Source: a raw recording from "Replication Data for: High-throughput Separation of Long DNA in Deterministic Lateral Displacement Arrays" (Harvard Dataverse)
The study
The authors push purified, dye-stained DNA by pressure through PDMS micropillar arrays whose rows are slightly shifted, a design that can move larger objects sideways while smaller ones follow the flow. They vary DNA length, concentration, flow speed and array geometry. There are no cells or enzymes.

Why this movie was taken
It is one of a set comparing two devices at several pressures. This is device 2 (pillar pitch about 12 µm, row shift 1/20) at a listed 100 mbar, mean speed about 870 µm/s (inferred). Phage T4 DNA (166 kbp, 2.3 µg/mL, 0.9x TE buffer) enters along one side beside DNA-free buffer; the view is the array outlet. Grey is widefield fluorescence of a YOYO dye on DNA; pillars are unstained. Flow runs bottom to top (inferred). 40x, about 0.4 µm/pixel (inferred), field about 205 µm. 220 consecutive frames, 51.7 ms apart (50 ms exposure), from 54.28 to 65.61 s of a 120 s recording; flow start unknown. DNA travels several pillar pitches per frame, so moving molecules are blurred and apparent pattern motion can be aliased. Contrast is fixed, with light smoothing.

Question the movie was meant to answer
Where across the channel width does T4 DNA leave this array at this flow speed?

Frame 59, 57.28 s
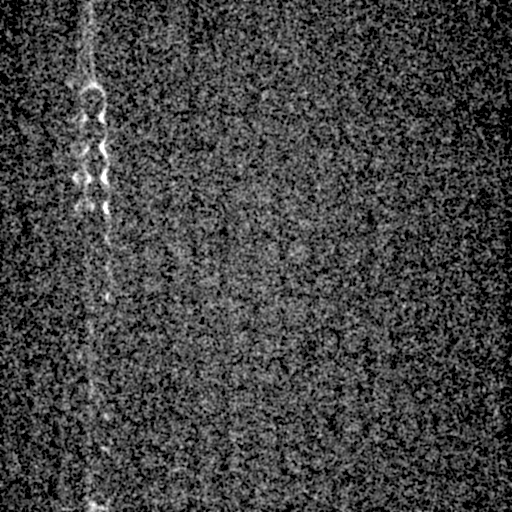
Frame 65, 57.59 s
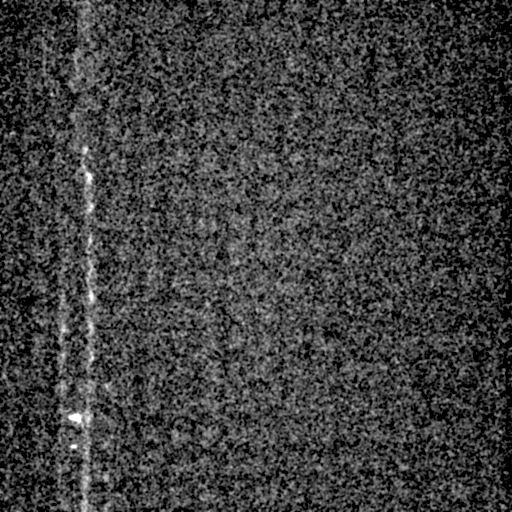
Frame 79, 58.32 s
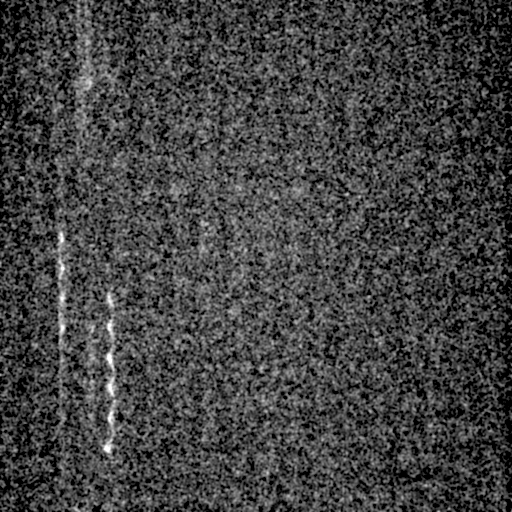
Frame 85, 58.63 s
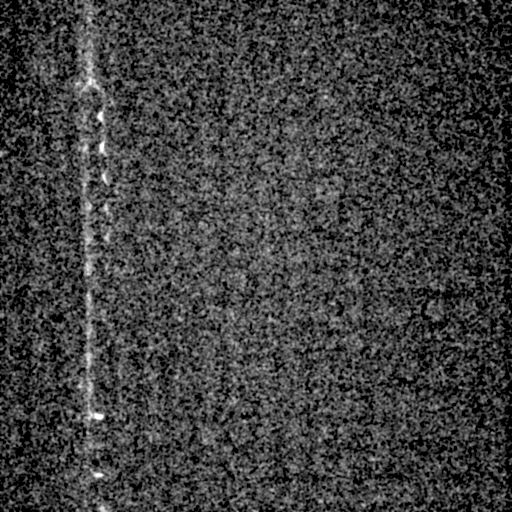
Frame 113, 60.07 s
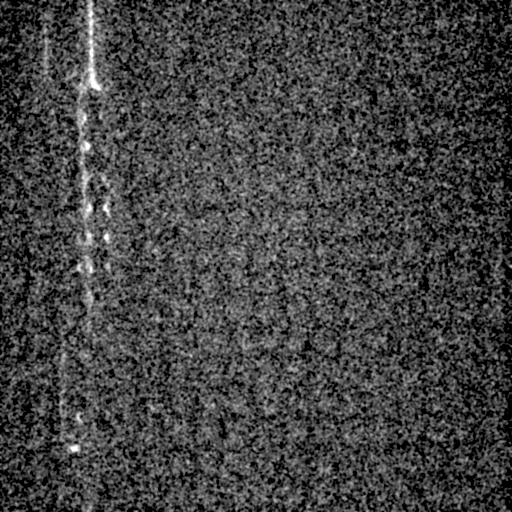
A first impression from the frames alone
Each gap seems to carry two kinds of DNA lane: a smooth, faster one and a beaded, slower one, repeating one pillar pitch apart. DNA does not spread evenly across a gap. It keeps returning to about four positions that form two sets, each spaced by roughly one pitch. Near 25 and 36 µm it is mostly smooth and thin, as at 57.44, 58.32 (left streak), 63.64 and 64.94 s; tracked signals there ran at about 1-1.2 mm/s. Near 32 and 43 µm it is mostly beaded with a bright node at each row, as at 57.18, 62.66, 63.33, 64.26 and 65.51-65.61 s, and it often moves at 0.24-0.9 mm/s. The right-hand flank of each pillar column therefore seems to hold the slow, beaded form. Position in the flow profile explains the speed and beading, but not why only two positions per gap are filled. A guess is that molecules in continuous pillar contact (bump-like) and molecules following the flow coexist, perhaps with different conformations. Exceptions exist, such as a 43-44 µm signal at about 930 µm/s.

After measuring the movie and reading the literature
DNA lanes beside pillars, not two DNA types
In one movie, long DNA leaving a pillar array is seen most often in lanes beside the pillars, but its speed changes gradually with distance from the gap centre and the supposedly beaded side is not more beaded, so two kinds of DNA motion are not needed to explain the lanes.

Not tested: tracers or short DNA at the same pressure, and DNA inside the shifted rows. The cause is therefore inferred.

In this array, pillar rows are offset so that large objects are pushed sideways. T4 DNA, long enough to span several pillars, leaves the N = 20 device at 100 mbar close to one side. The first reader saw four lanes and proposed that each gap carries a smooth, fast form and a beaded, slow form.

The lanes are real in this movie: resolved DNA lies on both flanks of two pillar columns, near 25, 32, 36 and 43 µm. Right-flank lanes are narrow; the main left-flank lane is broad and reaches the gap axis. Only one gap has both flanks well filled. Only 1 of about 927 resolved peaks there lies at 0.47-0.55 pitch, yet the time average barely dips.

Left-flank lanes are faster on average, about 890-930 against 640-730 µm/s. But speed falls from axis to pillar in 27 of 28 adjacent bands over all four lanes, and at three matched distances the right flank of column A is as fast as or faster than the facing left flank. Overlapping blur means a mixture within a lane cannot be excluded.

Beading does not separate the flanks at 100 mbar: 0.57 and 0.58 for the two brightest lanes, 339 and 311 nodes. Against this, at 200 mbar the right flank is more beaded in 2 of 2 gaps, with separate intervals in one, although brightness differs. Beading also rises towards the pillar in only 2 of 4 lanes at 100 mbar.

The plain reading is flow position: near a pillar, fluid slows between rows, so DNA there moves more slowly. A 2D flow model agrees in direction, not in detail: axis speed is higher than the inferred mean allows. The paper already states that long DNA forms blobs in these slow areas.

One further detail: the row shift is plain only in the lowest rows and nearly vanishes over the last ten or so, in 3 of 3 movies measured; DNA crossing between pillars of a column stops at the same place in both movies checked. Lane persistence is probably a property of an unshifted outlet section, but the device drawings could not be read.

The remaining dip is clear at 200 mbar, weak at 10 and replaced by one main position at 1.7 mbar. Feed position, missed dim DNA, or partial holding at the wall could each cause it. All these movies show one device and view. Searches found the ingredients but no identical measurement.

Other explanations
1. Two populations, bump-like at the right flank and flow-following elsewhere. For: AR and BR are narrow and slower on average; pillars shift right downstream, so the right flank is where displaced DNA would be held; right flanks have lower gap/node values at 200 mbar. Against: AR is not slower than BL at matched distance; BL and BR equally beaded at 100 mbar. Blurred bands cannot exclude a mixture inside one lane. About 15-20% as a contribution to lane position; about 10% as main cause of speed.

2. One molecule draped over a pillar fills both flanks. For: loops are visible in the lowest rows. Against: no correlation between flank lanes. About 10%, occasional events.

3. Detection: fast, dim or steady mid-gap DNA is missed. For: the time average barely dips at 100 mbar and shows no separate left peak at 10 mbar; background subtraction removes steady signal. Against: the faster band u = 0.61-0.69 is detected, and a real dip remains in the 200 mbar average (99, 30, 45). About 35% as main cause of the dip.

4. The feed occupied only certain streamlines. For: occupied gaps change with pressure. Not testable without tracers. About 35% for the dip.

5. Aliasing. Against: single-peaked lags of 3-5 rows per frame with roughly double lag at two frames. Below 5% at 100 mbar; cannot be excluded at 200 mbar.

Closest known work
Nearest, opened: PMC9611613 (source). Same data; reports DNA blobs in slow areas between rows linked by stretched segments, the same beading. Left as new: only that, in this movie, lane speed depends gradually on position in the gap, plus the dip in resolved DNA.

PMC12177873 (opened, selected passages): theory for slanted pillar arrays; average speed depends on position in a nonuniform flow, with zigzag and displaced modes. Same principle; rigid particles, no DNA images.

PMC10893274 (opened, selected passages): DNA in regular pillar arrays with depletion zones, vortices and blobs. Differs: elastic, unsteady flow.

PMC6110767 (abstract opening only): flow lanes and local speeds in lateral displacement devices; not DNA.

PMC11587867 (tried, not available).

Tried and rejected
Pillar centres from dark rims: differed by about 3 px from centres implied by DNA around the pillars, and symmetry fitting failed near bright lanes. I used a gap axis at u = 0.63, from DNA rings and the speed maximum; the second is near the window limit.

Speeds near 1,900 µm/s at 200 mbar: limited by visible rows, not interpreted; one bootstrap unstable.

Beading without a brightness window: superseded by a check, which shares a window but does not fully equalise brightness. Left gap right flank (5 nodes) and right gap left flank (10) were too few.

Per-event speeds with intervals at matched positions were not run; no call remained.

Could the processing create the result? The 50 ms exposure weakens and smears fast DNA, peak finding hides shoulders, and subtracting a temporal percentile removes steady signal: these can create or deepen the dip. Widefield imaging averages over depth, mixing speeds. The excerpt is about 11 s of 120 s. They do not readily create four fixed lanes or the row-shift change.

